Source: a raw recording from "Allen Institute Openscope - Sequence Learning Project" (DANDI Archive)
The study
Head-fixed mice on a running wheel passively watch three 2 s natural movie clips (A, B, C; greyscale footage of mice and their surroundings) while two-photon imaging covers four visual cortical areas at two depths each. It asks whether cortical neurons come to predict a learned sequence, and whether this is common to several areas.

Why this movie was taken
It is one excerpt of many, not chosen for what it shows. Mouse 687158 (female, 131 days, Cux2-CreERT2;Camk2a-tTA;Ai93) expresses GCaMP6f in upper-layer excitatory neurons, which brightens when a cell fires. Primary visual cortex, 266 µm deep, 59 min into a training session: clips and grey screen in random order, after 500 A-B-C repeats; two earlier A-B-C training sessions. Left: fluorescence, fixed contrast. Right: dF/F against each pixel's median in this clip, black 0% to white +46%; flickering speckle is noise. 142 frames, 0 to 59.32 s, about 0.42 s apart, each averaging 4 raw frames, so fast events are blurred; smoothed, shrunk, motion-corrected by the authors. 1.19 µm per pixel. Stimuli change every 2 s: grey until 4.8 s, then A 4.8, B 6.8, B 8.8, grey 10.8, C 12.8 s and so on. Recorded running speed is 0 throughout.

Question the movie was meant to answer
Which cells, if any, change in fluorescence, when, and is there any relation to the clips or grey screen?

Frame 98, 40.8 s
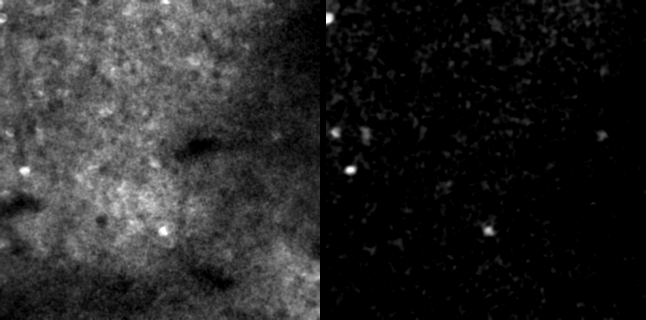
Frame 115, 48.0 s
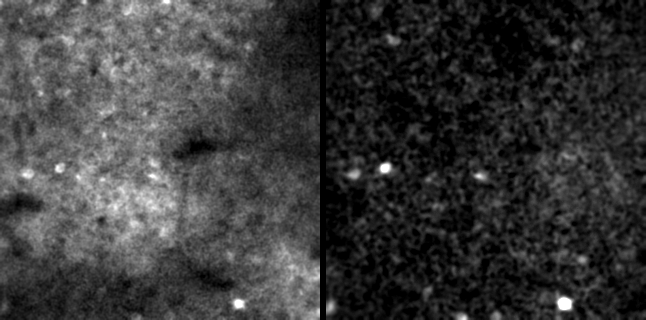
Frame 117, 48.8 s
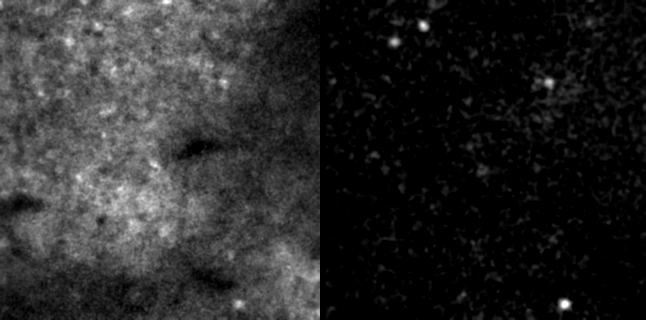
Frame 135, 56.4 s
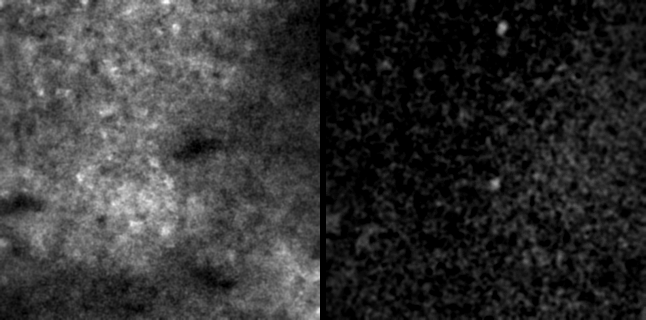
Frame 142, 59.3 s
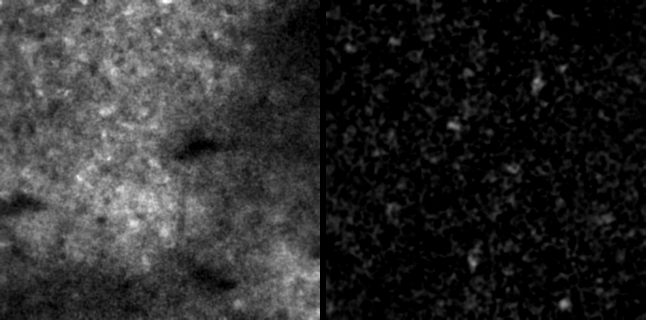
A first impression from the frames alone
The set of neurons joining late in clip B changes partway through the minute. Seen: wide recruitment about 1-1.6 s into B recurs, but the bottom neuron is silent in the first four Bs and strong in the last three (about 48.0, 52.2, 58.1 s), followed by upper-left neurons in similar order at 48.0-48.4 and 58.1-58.5 s. Conversely, a cell in the bright lower-right neuropil appears around 7.6, 10.1 and 19.4 s, in the first three Bs, and was not noticed in the last three. The clip is identical each time. Inference: a slow change in brain state, eye position or excitability may switch which cells the clip recruits; true drift of the code is another possibility. Established knowledge: V1 responses to repeated natural movies vary in strength from trial to trial.

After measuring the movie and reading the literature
Different neurons answer the same clip over time
In one minute of mouse visual cortex, one neuron ignored the first four full showings of a film clip and fired strongly in the last three, and only 8 to 12 of about 55 responding neurons fired in both early and late showings, but seven showings are too few to tell a switch from neurons that answer only now and then.

Does the set of V1 neurons answering clip B change within a minute? For single cells, yes. For the population, it is suggestive only: with the bottom neuron removed, the best split of the seven Bs falls after the fourth, but the exact trial-order p is 0.057, the floor for seven trials, and 0.20 once the adjacent 8.8 s trial is dropped. I withdraw the stronger value in a check, which lost ties.

Seen: the bottom neuron is silent in 4 of 4 early Bs and strong in 3 of 3 late ones (3, 2, 2, 1, then 101, 93, 94%). An upper-left neuron is strong in 2 of the last 3 and absent in the first 4. Of 59 cells active in any B, 35 fired only early, 12 only late and 12 in both; of 26 that fired at least twice, 14 were one-sided, against 8 on average for other partitions. Motion is at most 0.1 px and the structural image is stable.

Corrections: the early Bs are not one ensemble. The lower-right 'cell' is at least two neighbours. The bottom neuron also fires in a late clip A (73%), so its awakening is not specific to B.

Meaning: one neuron could be followed into two earlier sessions of the same mouse. At its matched position every frame above z 6 falls in B, yet it skips many Bs, with no early/late order. In that cell preference looks stable and participation intermittent, which speaks against a newly learned code. This is one cell; as a group, B-preferring cells keep the preference only modestly. The bottom neuron cannot be followed.

Whether a slow shared state groups the responses is untested: no pupil or gaze is available and running is zero. Shuffling cells independently argues for shared structure (p 0.017 without 8.8 s), but A and C of this movie show no significant split, and two of four other testable movies show none. The AM movie does, in all three clips, with similarity falling with lag. Preceding grey is a confound for upper-left, though it fails for the bottom neuron.

Processing could not create the events; averaging blurs timing, and a one-minute excerpt cannot show whether the change lasts.

The nearest opened paper, PMC9481246, already shows V1 similarity across movie repeats falling with behavioural change; PMC8397750 shows stable timing with unstable gain. What remains is a small, fast example. The first reader's proposed test, similarity against lag over all Bs in the session, matched for pupil, gaze and predecessor, is still needed.

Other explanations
1. Unreliable responding with no shared time structure beyond adjacent Bs: about 35%. For: most ROIs fire in only one B; exact order p 0.057 and 0.20. Against: independent-cell shuffle, p 0.017 without 8.8 s.
2. Stimulus history: about 10% as main cause, a real confound. Two of the last three Bs follow grey, none of the first four do, and the 46.8/56.8 s pair is the most alike late pair (0.42-0.46). Against: the bottom neuron is silent in the A-preceded B at 6.8 s and strong in the A-preceded B at 50.8 s; upper-left fired without preceding grey in rec_16015204; same-predecessor pairs are scarcely more alike overall (0.076 v 0.019).
3. Lasting drift or plasticity of the clip's code: about 3%. Against, in one cell only: upper-left preferred B days earlier. Not testable in the bottom neuron.
4. A bout of raised excitability in the bottom neuron: about 60% for that cell alone, as it also fires in A at 49.6 s. Untested mechanism; does not explain the other late-only cells.
5. Focus, motion or processing artefact: about 3%. Four-frame averaging hides timing but cannot create a 100% event; dF/F against the clip median cannot make a cell silent for 47 s. Excerpting matters: a minute picked from a 20-min block cannot show whether the change lasts, and the split was noticed after looking.

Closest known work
Nearest: PMC9481246 (opened in passages; Contribution of behavioural variability to representational drift). Same: similarity of mouse V1 population vectors to repeats of one movie falls as pupil size and running change, within and between blocks, and slow behavioural modulation can look like drift. Differs: Neuropixels, 30 s movie, pupil measured, blocks over an hour apart. Left as new: only a one-minute, cell-resolved example without measured state.
PMC8397750 (opened in passages; Stable representation of a naturalistic movie emerges from episodic activity with gain variability). Same: sparse, well-timed, stochastic episodes with stable timing and unstable gain, as in the upper-left cell. Differs: weeks.
PMC8397766 (opened in passages; Stimulus-dependent representational drift in primary visual cortex). Drift of movie responses across sessions, not explained there by eye movement or arousal, which bears against a state account at that scale.
PMC4534383 (abstract only): shared multiplicative and additive variability in visual cortex.

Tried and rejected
Trial-order p in a check: rejected after exact enumeration. Global switch at about 46 s: last 12.6 s hold 19 window-only cells, other windows 15-28. Preceding stimulus as general determinant: same v different predecessor 0.076 v 0.019 main, 0.274 v 0.272 rec_16015478, 0.031 v -0.001 rec_16015204. Bottom cell alone making the late trio: trio still ranks first without it. Carry-over from adjacent Bs: not rejected for the change point, since p rises to 0.20 without 8.8 s. Motion or focus. Edge-block count: 3 v 0.69 expected, p 0.042, marginal. Following the bottom cell across days: impossible.

